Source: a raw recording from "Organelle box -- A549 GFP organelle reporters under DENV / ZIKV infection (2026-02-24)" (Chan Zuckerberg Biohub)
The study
Live A549 human lung adenocarcinoma cells, each well carrying one GFP-tagged organelle marker, were imaged in 3D every 6 h on a spinning-disk confocal in four conditions: two uninfected replicate wells, dengue-infected and Zika-infected. The collection pairs organelle reporters with label-free phase.

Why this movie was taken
It is one uninfected control field, from well B5, to compare with infected wells C5 (dengue) and D5 (Zika) carrying the same marker. Left: GFP-RAB11A, a marker for recycling endosomes, as a maximum projection that may not span the cells' whole depth, reduced in size, gamma 0.7; the brightest parts can saturate. Right: one plane of phase reconstructed from brightfield, same field. 0.352 µm per pixel. Only 4 frames, at 0, 6, 12 and 18 h after the first; filming began a few hours after virus was added to the infected wells. Cells can move, divide or detach unseen between frames. Contrast is fixed, with no added correction for bleaching, drift or focus. Virtual-stain channels are not shown. The field was not chosen for its content and may be uneventful.

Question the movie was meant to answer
Without virus, how do RAB11A signal, its distribution and the cells' appearance compare across the 18 h?

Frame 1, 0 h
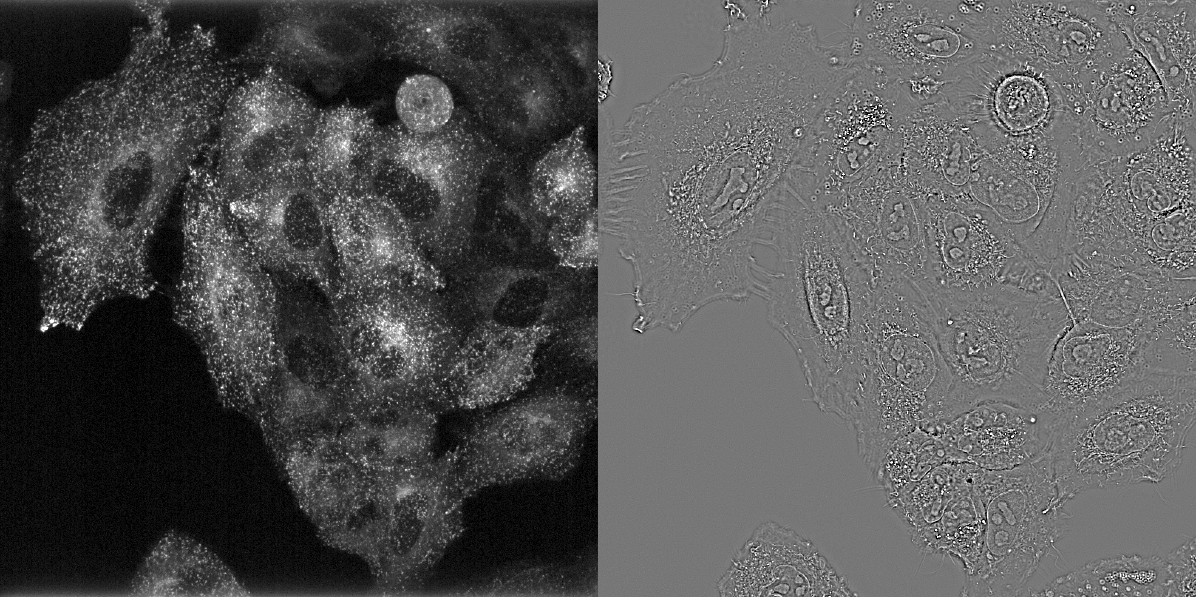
These A549 lung epithelial cells are running the slow recycling route, which returns internalised receptors and adhesion proteins to the surface. In other work, GTP-bound RAB11A sits on recycling-endosome membranes and recruits FIP adaptors. These link carriers to dynein, which gathers them near the centrosome, and to myosin V, which helps deliver them to the cortex; inactive RAB11A is held in the cytosol by GDI.

The GFP-RAB11A here fits that cycle. Hundreds of separate puncta fill each cell out to its margins, several cells also concentrate signal beside the nucleus, probably the pericentrosomal recycling compartment, and a faint cytosolic haze surrounds dark nuclei. Signal differs greatly between neighbours, probably through reporter expression and cell thickness. RAB11A is also dense at a corner of the large, flat cell at the island's edge, perhaps delivery to, or membrane folding at, a protruding or retracting margin.

The phase image shows a healthy, spread epithelial island with clear nucleoli and open space to grow into. One cell has rounded up, with fine fibres still tethering it and RAB11A spread throughout; it is probably in mitosis, though a detaching cell could look similar.

The control asks how much this pattern drifts without virus, setting the baseline for dengue and Zika.

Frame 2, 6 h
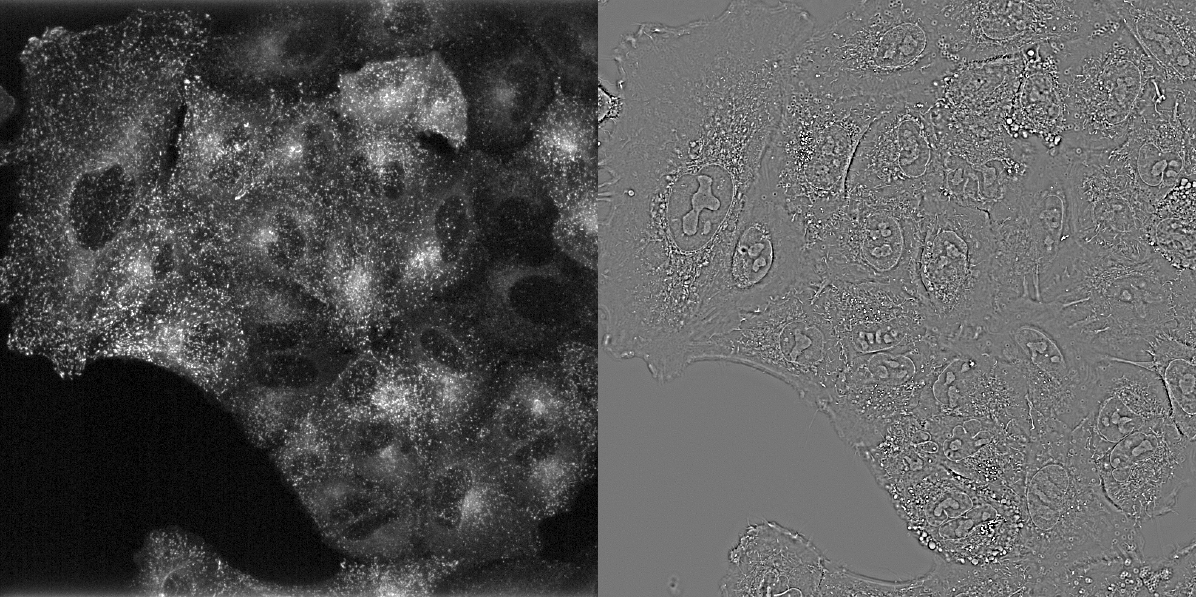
The island is closing up and probably dividing while its recycling system keeps the same basic layout. The open area beside it has shrunk by about a quarter, and a smaller opening on the island's far side has mostly filled. The large edge cell has spread against its neighbours, leaving one narrow slit, and the lower margin now meets a lamella from the separate cell below. The free edges between these contacts are smooth concave arcs, probably actomyosin tension between anchored points. RAB11A puncta are densest in a cell bordering the upper arc, about 10 µm from the gap.

The rounded cell is gone. Two flattened cell bodies with similarly strong, diffuse RAB11A signal occupy its place, joined along a straight seam, and each already brightens near its middle. Phase outlines only one nucleus clearly. It probably divided and its daughters respread, which fits better than detachment, though the division itself fell between frames.

Compact juxtanuclear RAB11A clusters look sharper in some cells, yet bright clusters are about as frequent for the area covered as at 0 h, roughly one per 1,000 µm², and peripheral puncta persist. So endosomes probably regroup cell by cell rather than being drawn inward across the sheet; cell thickness or focus could also sharpen a cluster. The large cell's dense corner has faded, fitting a transient margin state.

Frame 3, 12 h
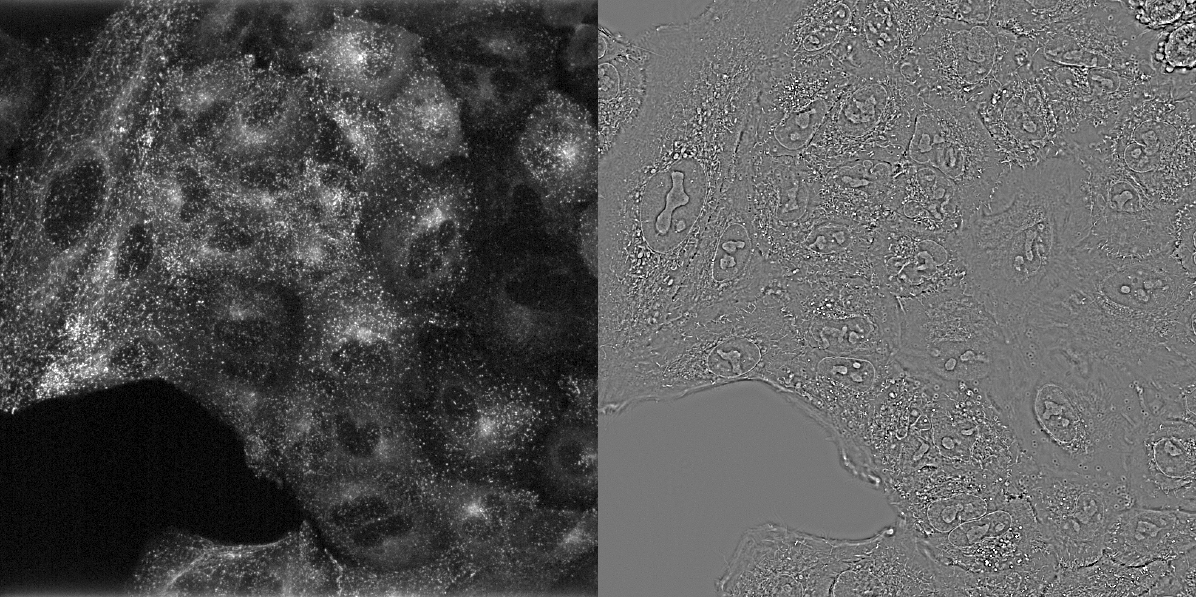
The large edge cell has probably come under tension along its length. Its RAB11A, which showed no preferred direction before, now lies in long streaks parallel to its body, and phase shows matching lengthwise texture. Carriers are probably following microtubules or actin bundles aligned by the stretch, though membrane folds could add to the streaks. The cell below shows a second case: a thin RAB11A strand bows parallel to its concave free edge, where tension is also likely.

The slit beside the large cell has closed, and the gap has lost about another fifth of its area. RAB11A is still concentrated where the sheet meets the gap, including the end that has advanced furthest, by up to about 20 µm; recycling may supply membrane and integrins there. In A549 cells the RAB11 effector RCP promotes migration and N-cadherin recycling (PMC5739595). The cell below has also spread into the gap, while the ruffled flank has gained at most about 9 µm and its lower tip has held.

The two probable daughters, still strongly labelled, have separated, and phase now shows a nucleus in each, which strengthens the case for division. One has a compact juxtanuclear cluster and the other a looser one, fitting recycling endosomes held at a centrosome. Broad, flat cells also carry such clusters, so crowding is not needed to form them. A rounded pair at the field's corner may be dividing or detaching. Puncta plus clusters persist overall, so the uninfected drift is mostly cell-by-cell rearrangement.

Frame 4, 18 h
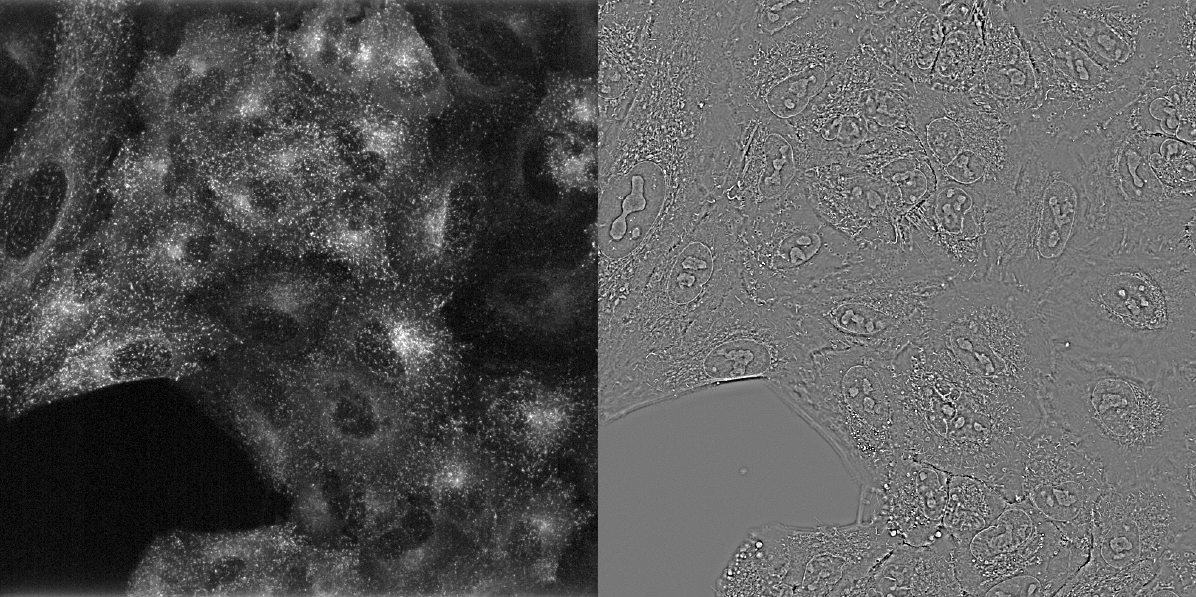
The gap has nearly stopped closing, losing only about 6% of its area. The sheet above it has moved less than 2 µm, and the previously ruffled flank has smoothed into straighter segments, probably as actomyosin tension overtakes protrusion; most of the gain is a thin lamella filling the corner between flank and lower cell. RAB11A within 10 µm of the sheet's edge has thinned, while a looser cluster remains farther back, beside a neighbouring cell's nucleus. That fits less delivery to a stalled margin, but cell movement could also explain it.

The large elongated cell has shifted outward by about 15 µm, recognisable by its dumbbell nucleolus. Its RAB11A is still aligned lengthwise as strongly as at 12 h, with a bright strand curving along the nucleus, but puncta stand out less from the haze. The aligned tracks have therefore probably lasted, while carriers are fewer, more diffuse or less well focused. In the cell below, the strand along the free edge is no longer seen as that edge has advanced and straightened.

At the field's border, the place of one strongly labelled cell is taken by two adjoining cells, each with its own cluster. It probably divided unseen, though a neighbour could have moved in. The earlier probable daughters seem packed together again beside a third labelled cell. The rounded pair is gone, and whether it respread or detached is unclear.

Over 18 h, uninfected cells show no uniform gain, loss or collapse of RAB11A. An infection effect would have to exceed this cell-by-cell remodelling.

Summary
RAB11A recycling endosomes return internalised receptors and adhesion proteins to the surface; in other work, dynein gathers them near the centrosome and myosin V helps deliver them to the cortex. These uninfected A549 cells kept that organisation throughout, with puncta reaching the margins and clusters beside many nuclei, while individual cells rearranged.

At 0 h the cells formed an island with open ground around it and one rounded, probably mitotic cell. By 6 h two flat cells with similarly strong RAB11A signal occupied its place and the island had spread. At 12 h the large edge cell's RAB11A lay in lengthwise streaks, and RAB11A was dense along the sheet's free edge, as in one cell there at 6 h. By 18 h the streaks remained aligned but their puncta were less distinct, the edge signal had thinned, and the gap had nearly stopped closing between straighter margins, probably under actomyosin tension. The main gap lost about 25%, 21% and 6% of its area in successive intervals.

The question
The movie answers this partly. All four frames show puncta plus juxtanuclear clusters. Mean RAB11A signal in the covered area stays within about 4%, and bright clusters stay near one per 1,000 µm², so there is no field-wide gain, loss or collapse. Puncta density and contrast drift down by about a tenth. Distribution changes locally: density at the gap edge is high at 6 and 12 h and lower at 18 h, and streaks appear in the large cell by 12 h and persist. Phase shows mostly spread cells with clear nucleoli, a closing sheet and occasional rounding (0 and 12 h), without widespread death.

Cells enter, leave and divide between frames, and focus or bleaching is uncorrected, so small intensity trends remain unresolved. This one field sets a baseline; it cannot show what dengue or Zika changes without C5, D5 and the replicate control.

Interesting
1. RAB11A crowded the sheet's free edge at 6 and 12 h while the gap was closing, then thinned by 18 h as advance stalled. Recycling may be matched to protrusion, though migration of a RAB11A-rich cell could explain it. Confidence: low to moderate. Test: minute-scale imaging with a membrane marker, and acute RAB11A inhibition during gap closure.

2. Lengthwise RAB11A streaks appeared in the large edge cell by 12 h and were equally aligned at 18 h, while a strand along the lower cell's concave edge was seen only at 12 h. Tension may align carrier tracks for as long as it lasts. Confidence: moderate for the streaks, low for the cause. Test: co-image microtubules and actin, stretch cells, and depolymerise each filament.

3. The large cell's nucleolus looked dumbbell-like from 6 to 18 h. Fusing nucleoli normally round up, and modelling suggests the chromatin network slows their coalescence (PMC8613291), so chromatin or nuclear stretch may hold this one elongated. Alternatively, separate lobes may overlap in the phase plane. Confidence: moderate for shape, low for mechanism. Test: 3D imaging of tagged NPM1, with DNA-content measurement to check for polyploidy.

